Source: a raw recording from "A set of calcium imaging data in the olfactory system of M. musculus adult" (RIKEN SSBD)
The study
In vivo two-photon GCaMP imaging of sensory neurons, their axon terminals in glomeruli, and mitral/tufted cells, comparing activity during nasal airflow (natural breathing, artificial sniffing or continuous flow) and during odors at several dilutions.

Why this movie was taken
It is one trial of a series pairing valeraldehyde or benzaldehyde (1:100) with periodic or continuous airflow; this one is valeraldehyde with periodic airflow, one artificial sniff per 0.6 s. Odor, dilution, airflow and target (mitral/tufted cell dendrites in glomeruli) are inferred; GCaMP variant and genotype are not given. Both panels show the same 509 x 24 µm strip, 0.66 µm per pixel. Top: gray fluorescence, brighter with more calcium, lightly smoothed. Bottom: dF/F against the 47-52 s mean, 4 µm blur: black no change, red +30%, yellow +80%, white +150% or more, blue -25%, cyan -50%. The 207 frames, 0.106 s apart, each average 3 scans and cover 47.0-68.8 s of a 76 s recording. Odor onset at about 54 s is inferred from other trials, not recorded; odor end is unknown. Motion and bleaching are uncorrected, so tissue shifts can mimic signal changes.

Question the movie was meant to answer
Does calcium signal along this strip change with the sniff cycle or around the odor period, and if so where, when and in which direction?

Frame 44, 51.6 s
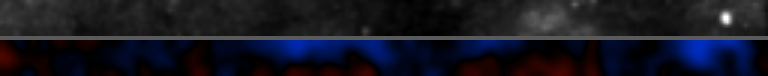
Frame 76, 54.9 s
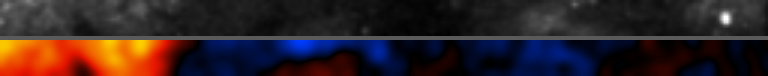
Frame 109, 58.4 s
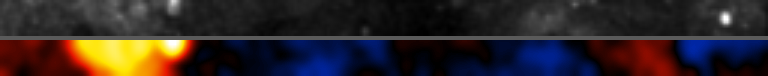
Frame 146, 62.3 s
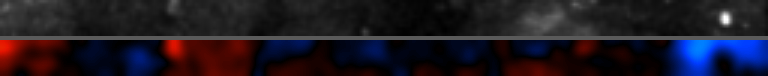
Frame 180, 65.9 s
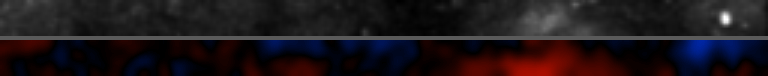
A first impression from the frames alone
The tufts pause at both odor onset and odor offset, and fire in between. Seen: after 54.5 s the tufts miss two sniff bursts and sink to about a third below their mean (55.7 s). They resume at under half height while the neighbouring response continues, then fall silent again from about 60.4 to 61.7 s, to nearly half below the mean. Simple odor-long inhibition would not predict recovery during odor and a deeper pause once it ends. In the sister trial with continuous airflow the same odor reportedly excites these tufts. Inference: odor and airflow may drive the same sensory neurons, so a change in drive leaves them briefly unable to follow the sniff. Alternatives are inhibition that adapts and then returns, or a pressure step from the odor valve. Other regions keep pulsing, which argues against a complete loss of airflow.

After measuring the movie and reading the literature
Glomerulus skips sniffs when odor starts, then stops
In two of two repeat trials in one field of view, a spot in the mouse olfactory bulb that pulses with every puff of clean air skips a puff just after valeraldehyde arrives, follows the next eight at reduced size, skips again when the odor stops, and then returns stronger than before; why is not known.

What cannot be tested comes first: there is no flow trace, no blank-valve trial and no recording of sensory terminals, so the cause is open. The most direct check of my preferred cause went against it: under continuous airflow the tuft is not clearly below baseline after the odor.

The event itself is real, in 2 of 2 valeraldehyde trials from one field of view. In clean, pulsed air a patch of presumed mitral/tufted dendrites brightens with 12 of 12 artificial sniffs in each trial. The first valeraldehyde sniff evokes a blunted, slowly decaying response. The next evokes almost none: modulation is 0.07 and 0.06 in the two trials, against 0.34-0.43 in clean air. The patch then follows 8 of 8 odor sniffs, all weaker than clean air. After the last odor pulse it misses one sniff (0.02 in both) and answers the next weakly (0.18, 0.33). It then follows 11 of 11, the first two or three more strongly than before odor. The dF/F panel shows the same gaps, and so does every tile of the patch.

Two details of the first report need correcting. Onset is one stretched response and one miss, and its minimum is no lower than other odor-time troughs. Only the offset gap falls below the ordinary floor.

A complete loss of airflow is unlikely. Period and phase carry through, and other areas peak on time at the missed sniffs. But at offset the unaffected tiles lie almost entirely in the left half of the strip and the affected ones in the right, so a local change of flow in the nose is not excluded. The on-time offset peak could also be release from suppression.

Under continuous flow the same odor excites the patch on 10 of 10 pulses in one trial. Direct excitation plus suppression that outlasts it would give the partial recovery and the deeper second gap, so these features do not argue against inhibition. The right-edge patch supports this: it is silent for about 2 s after odor, and is below baseline for a similar time under continuous flow. The tuft itself does not show this. Sensory neurons that stop following airflow explain the data almost as well. In the single benzaldehyde periodic trial the patch follows 0 of 8 later odor sniffs and 0 of 11 after odor.

The probable source paper could not be read, and its figures may plot these trials. The nearest paper opened, PMC8059884, shows adapting and suppressive responses over successive inhalations. The paired skips with overshoot were not found in the passages read. I rate it a repeated but modest new case of a known kind, cause unresolved.

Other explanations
1) Sensory-neuron origin (the first reader's idea: odor and airflow converge on the same neurons, and adaptation, depolarization block or antagonism leaves them unable to follow the sniff). About 35%. For: the first odor sniff is prolonged; under continuous flow benzaldehyde gives a transient fading within about 1 s in the right-edge ROI; duration depends on odor; the tuft is not below baseline after odor in 93. Against: 10 of 10 odor pulses are followed without decline in 93. Not excluded, because airflow sensitivity was never probed there.

2) Airflow or valve transient at odor switching. About 15%. For: no flow record or blank switch; at the missed offset sniff the unaffected tiles lie almost entirely in the left half (x 0-400) and the affected ones in the right half, which a local change of flow in the nose could give; in movie 90, ROI 90-160 also skips the first clean-air sniff. Against: odor ROI peaks on time at the missed onset sniff (55.20/55.28 s), ROI 285-315 at the missed offset sniff (60.76/60.82 s); the rhythm keeps its period (0.596-0.602 s) and tuft phase (0.13/0.13/0.19; 0.26/0.26/0.30). The 285-315 peak could be release from suppression rather than a puff, so it is not proof of normal flow.

3) Indicator effect: slow decay after the first odor response hides the next burst. A contributor at onset; under 5% as a full account, because the first peak is smaller than clean-air peaks and the offset fall is unexplained.

4) Motion, focus, bleaching or display: under 3%. Drift is below 1 px, mostly persists after recovery, and both panels agree.

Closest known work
Nearest opened: PMC8059884 (passages), mitral/tufted and glutamate imaging over successive inhalations, with facilitating, adapting and suppressive patterns depending on odor. Same: sniff-by-sniff nonlinear change. Left as new: paired skips at odor onset and offset of a clean-air rhythm, with overshoot; not seen in the passages read. It argues that suppression follows reduced glutamate input.

PMC3578271 (opened at passages): juxtaglomerular OFF and inhibited neurons. Same: activity tied to odor offset. Differs: OFF excitation in juxtaglomerular cells, not a gap in tuft output.

PMC6597857 (opened at passages): artificial inhalation imaging; clean-air responses in 9.5% of superficial tufted cells, inhalation-linked suppression in some. Differs: slow inhalation; passages read do not describe gaps at transitions.

PMC3027679 (opened at passages): imposed nasal flow patterns mitral/tufted activity, and continuous flow removes the rhythm. Offset dynamics not seen in passages read.

PMC3610170 (opened at passages): onset/offset responses in awake mice can follow sniff bursts; here the sniff is artificial and steady.

PMC13116878 (opened at passages): airflow drives about half of glomeruli at the sensory axon level.

Not opened: PMC8474650 and PMC4585128 (adaptation), PMC5719977 (background odor). Work on post-odor afterimages (Patterson 2013, cited in PMC8059884) was searched for and not found, so not tested.

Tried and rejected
- Airflow clock stopping or resetting: not supported by period, phase and on-time peaks elsewhere; a local flow change is not rejected.
- Phase cancellation between parts of the tuft: rejected by tile-wise modulation.
- Averaging 3 scans into one 0.106 s frame: cannot erase a burst that the same averaging shows in 12 of 12 clean-air sniffs. Gamma and smoothing: the separately computed dF/F panel shows the same gaps. Black clipping: tuft pixels stay at 6.8 or more in the gap, above the floor of 0. The excerpt ends at 68.8 s, so full benzaldehyde recovery cannot be timed.
- Motion, repeated frames, saturation: rejected.
- "Misses two bursts" at onset: corrected to one blunted plus one missed.
- Dip below ordinary troughs at onset: not supported.
- "Inhibition would not predict recovery and a deeper pause": not accepted.
- Lateral inhibition by the rebounding ROI 285-315: coincidence in time only; it also rebounds under continuous flow without clear tuft suppression.

